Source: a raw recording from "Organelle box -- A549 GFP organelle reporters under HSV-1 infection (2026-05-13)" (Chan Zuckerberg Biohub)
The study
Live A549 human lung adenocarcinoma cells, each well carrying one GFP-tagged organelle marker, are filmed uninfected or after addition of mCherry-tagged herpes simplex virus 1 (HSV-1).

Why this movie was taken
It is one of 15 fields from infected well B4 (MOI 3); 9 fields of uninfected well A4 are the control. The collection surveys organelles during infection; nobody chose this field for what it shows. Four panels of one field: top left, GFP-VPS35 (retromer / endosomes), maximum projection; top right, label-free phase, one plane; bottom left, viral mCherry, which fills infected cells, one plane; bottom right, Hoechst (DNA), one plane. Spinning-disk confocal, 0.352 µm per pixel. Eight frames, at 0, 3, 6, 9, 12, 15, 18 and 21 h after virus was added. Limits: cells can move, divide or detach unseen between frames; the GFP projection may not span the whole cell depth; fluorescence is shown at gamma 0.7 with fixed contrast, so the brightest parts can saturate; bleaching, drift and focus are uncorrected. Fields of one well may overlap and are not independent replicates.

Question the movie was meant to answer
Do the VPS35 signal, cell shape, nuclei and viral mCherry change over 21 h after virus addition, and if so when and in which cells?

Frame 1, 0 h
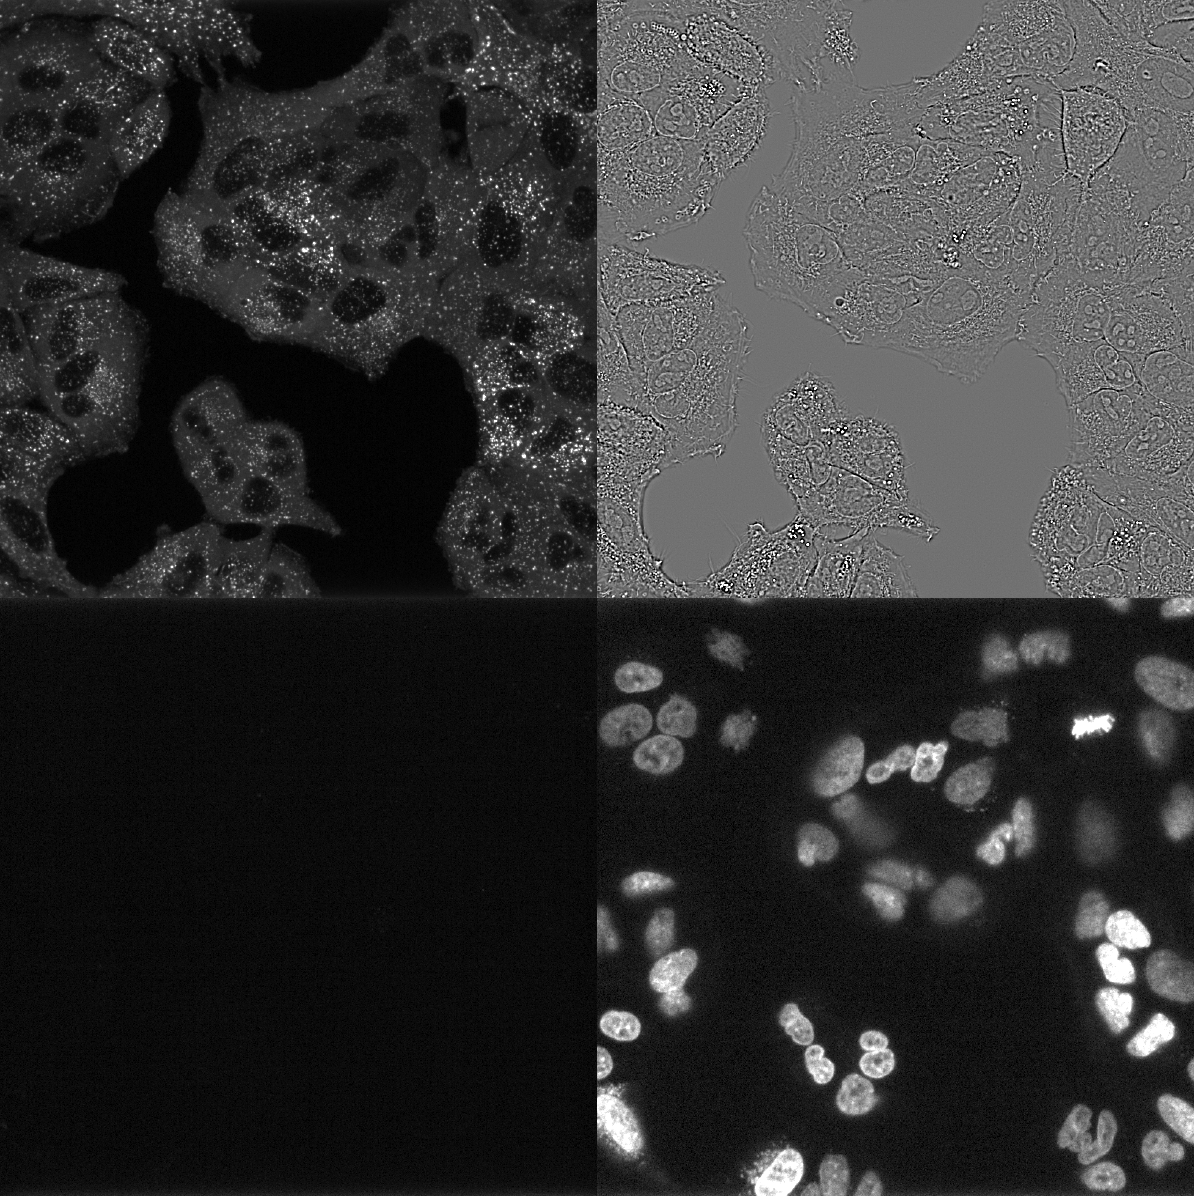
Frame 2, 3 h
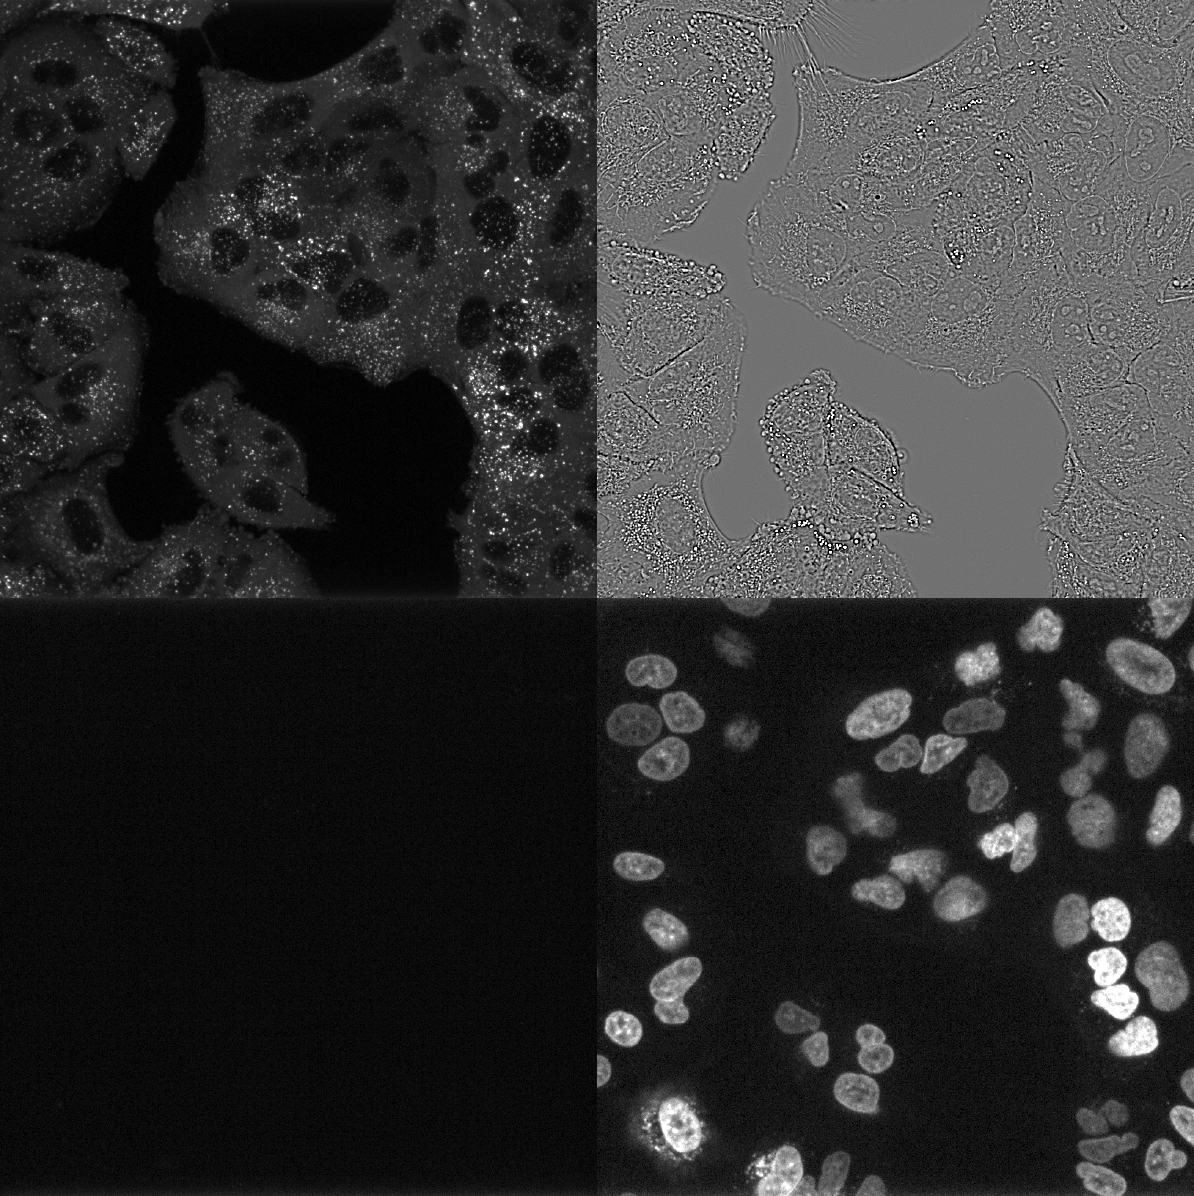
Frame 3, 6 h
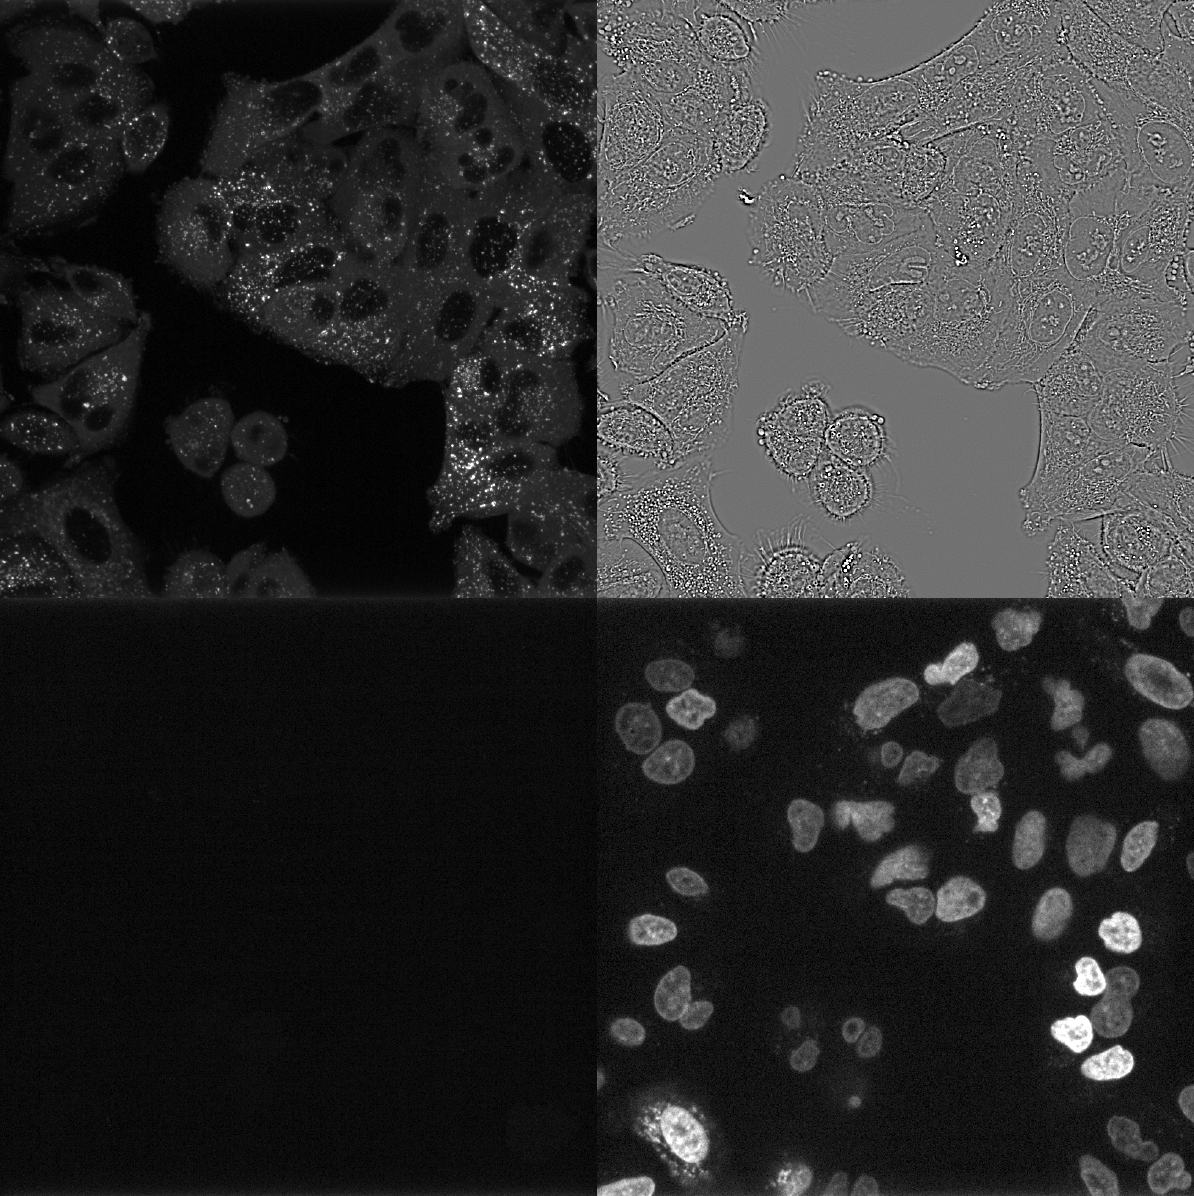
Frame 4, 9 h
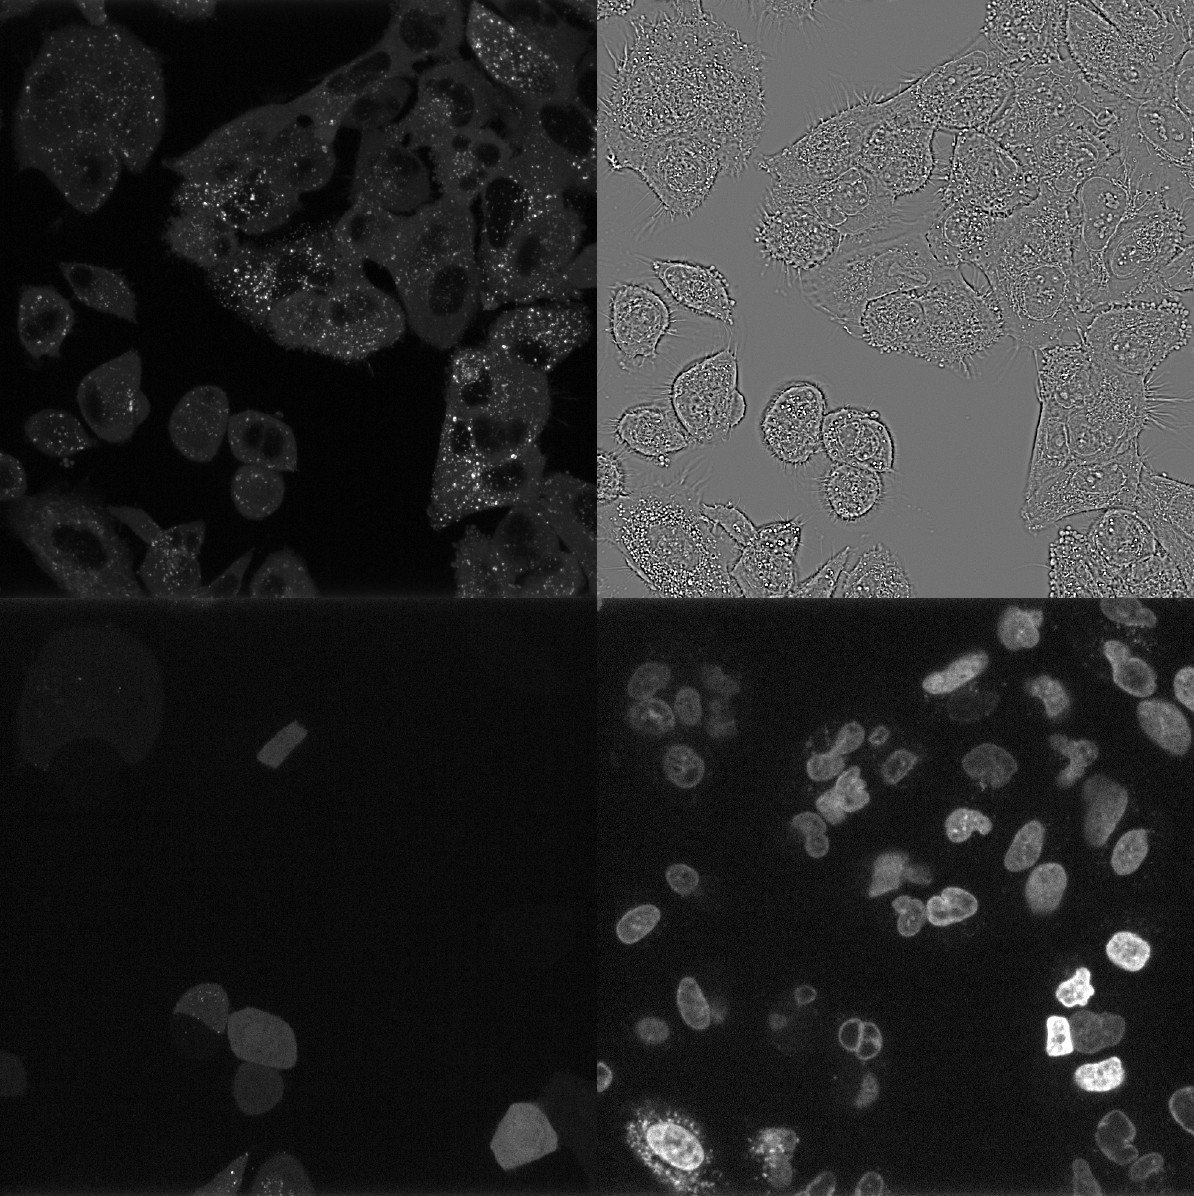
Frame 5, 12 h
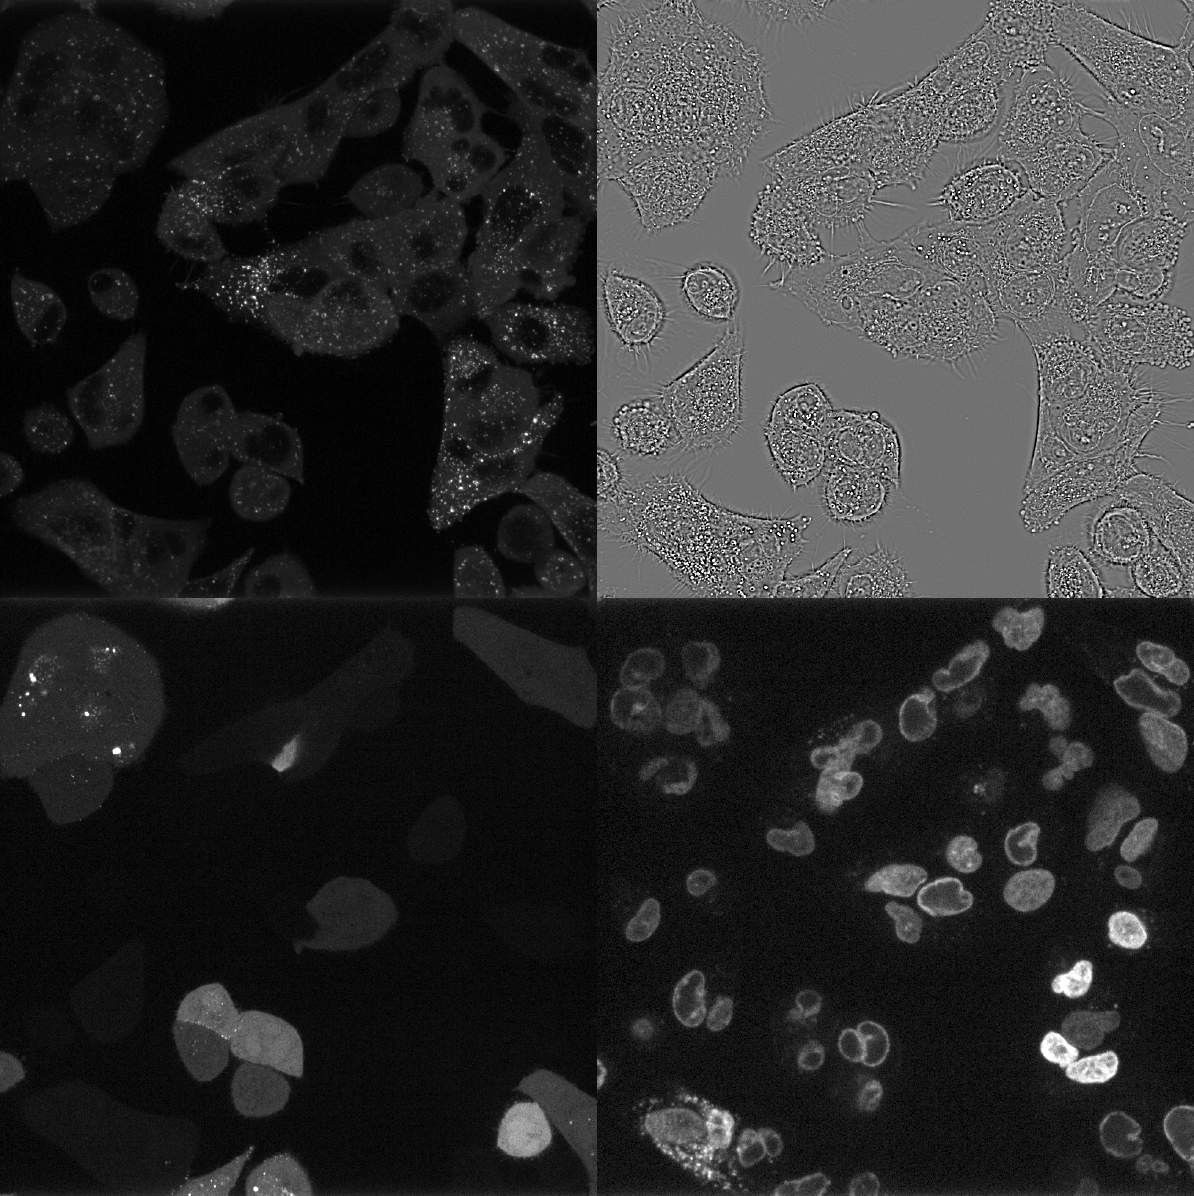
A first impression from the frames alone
The earliest VPS35 dimming may predict which cells express virus first. Seen: by 3 h, before any mCherry, bright VPS35 puncta fell most in the left and upper islands and least in the large island's centre and right side. The upper-left island and bottom-edge cells were positive by 9 h, while most of the centre and right side followed at 12-15 h or later. The match is incomplete, because some left-hand cells stayed mCherry-negative until 15-18 h. Inference: entry, incoming tegument or immediate-early activity may disturb retromer-positive endosomes, so VPS35 loss could report incoming virus load before the reporter does. Alternatively, cells with less retromer or less dense contacts may simply be more permissive.

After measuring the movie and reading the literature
Early VPS35 dimming did not predict virus onset
In one field the left-hand cells lost more of their endosome marker in the first 3 hours, but across 123 tracked nuclei in four fields of one infected well the strongest faders were not reliably the first to show the virus reporter.

The first reader saw the retromer marker fade first in left-hand islands and proposed that fading foretells which cells express the virus. The tests that would settle cause (inactivated virus, mock inoculum, replicate wells) cannot be run here. The test that can be run, cell-level correlation, gave no reproducible support.

Seen: by 3 h, before mCherry, puncta signal had dropped about 30-45% in the upper-left, mid-left, bottom and four-cell islands, about 20% in the centre and 10% on the right; a lower-left box fell only about 12%. Diffuse GFP fell too. Control fields lose 1% of GFP and have no left-right trend, so bleaching or illumination does not explain the pattern.

The match with reporter order is partial. At 9 h, 5 of 6 upper-left nuclei were positive, 2 of 3 in the cluster and 2 of 3 at the bottom edge, but only 1 of 5 mid-left nuclei despite strong dimming, and the weakly dimming lower right held one of the earliest cells. Across eight regions there is no correlation.

Across 123 nuclei in four fields, 25 of 60 strong puncta dimmers were positive at 9 h against 30 of 63 weak dimmers (p=0.59); pooled rho 0.02 (CI -0.17 to 0.21). Mean GFP leans toward the claim, 31 of 60 against 24 of 63, p=0.15, driven by two fields. In this field alone rho is -0.28 (p=0.06), stronger in slow-moving nuclei and not removed by adjusting for position; but the multinucleated upper-left mass supplies five of twelve positives, and a higher threshold reverses the difference. A small or local effect is not excluded. An artificial extra 14% GFP drop in early cells was detected; puncta needed about 26%.

Data limits: the maximum projection may miss part of the cell depth, and rounding or focus changes could alter brightness; the ring around each nucleus averages neighbouring cells in crowded islands; 3 h gaps cause tracking errors and 25 of 148 nuclei were lost before 9 h. These could weaken a true link or create local dimming. Saturation at 0 h was at most 0.1% of pixels.

What remains is an early GFP-VPS35 fall of 11-18% in four of four infected fields and 1% in two of two controls, one well each, cause untested. The nearest opened paper, PMC5676043, already tracked 400 tagged proteins to ask what predicts HSV-1 expression. I found no report of VPS35 dimming as a predictor, and these movies do not establish one.

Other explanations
1) VPS35 loss reports incoming virus load cell by cell (about 8%): needs a negative correlation in all fields; seen weakly in 2 of 4, opposite in 2 of 4, none significant alone. 2) Early dimming across the infected well, unrelated to reporter timing (about 50% as cause of the excess over control; compatible with the best explanation): 4 of 4 infected vs 0 of 2 control fields, but one well each, so inoculation handling, starting density, focus or well differences are not separated. 3) Cell state or crowding sets permissiveness (about 35% as contributor): lower starting GFP and lower local cover go weakly with 9 h mCherry (rho -0.20 each, p=0.03, uncorrected, near zero in B_4_10). 4) Rounding or focus change affecting GFP and Hoechst together (about 30% as contributor): correlated in main (0.42), weak or absent elsewhere (0.08, -0.05, 0.26). 5) Bleaching or uneven illumination as cause of the regional pattern (under 5%): controls lose 1% and have no left-right trend.

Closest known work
Nearest opened: PMC5676043 (passages read), Dynamic Proteomics of HSV infection: 400 YFP-tagged host proteins tracked in single HSV-1-infected cells, asking which levels at infection correlate with viral reporter expression. RFX7 and geminin stood out, most others showed small negative effects (<20%), and cell cycle, motility and local density predicted expression; 4 of 400 proteins clearly responded to infection. It differs in using starting level rather than 0-3 h change, and the passages returned did not mention VPS35. Left as new: only the early VPS35 dimming of this infected well, cause untested. Others: PMC10374626 (passages read), cell state helps predict HSV-1 infection in fixed multiplexed imaging; no live retromer. PMC7948757 (passages read), HSV-1 moves Rab4a early endosomes to the juxtanuclear region by stage; redistribution, not early dimming. PMC8066283 (passages read), added VPS35 lowers HSV-1 replication in HeLa without changing copies at 2 h; no single-cell dynamics. PMC5671993 (abstract only, not opened), onset of HSV-1 expression varies by more than 3 h between cells.

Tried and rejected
Tracking-free patch map: rho of dimming with onset +0.18 in main (claimed direction), -0.20, -0.29, -0.22 elsewhere. Partial correlations adjusting for starting signal, density and edge distance: GFP -0.27, 0.07, 0.27, -0.22; adding x position gives -0.35, -0.06, 0.26, -0.16, so main keeps a moderate association. 12 h or 15 h mCherry and 0-6 h dimming: no consistent sign. Higher onset thresholds (5, 8): no consistent difference. Stricter linking lost fast nuclei and was replaced. Phase-panel registration failed and was not used. The same-time VPS35-mCherry relation, tried as a positive control, also had mixed signs, so it did not validate the method; the injection test did. Hoechst lead not pursued: single plane, focus-sensitive, post hoc.

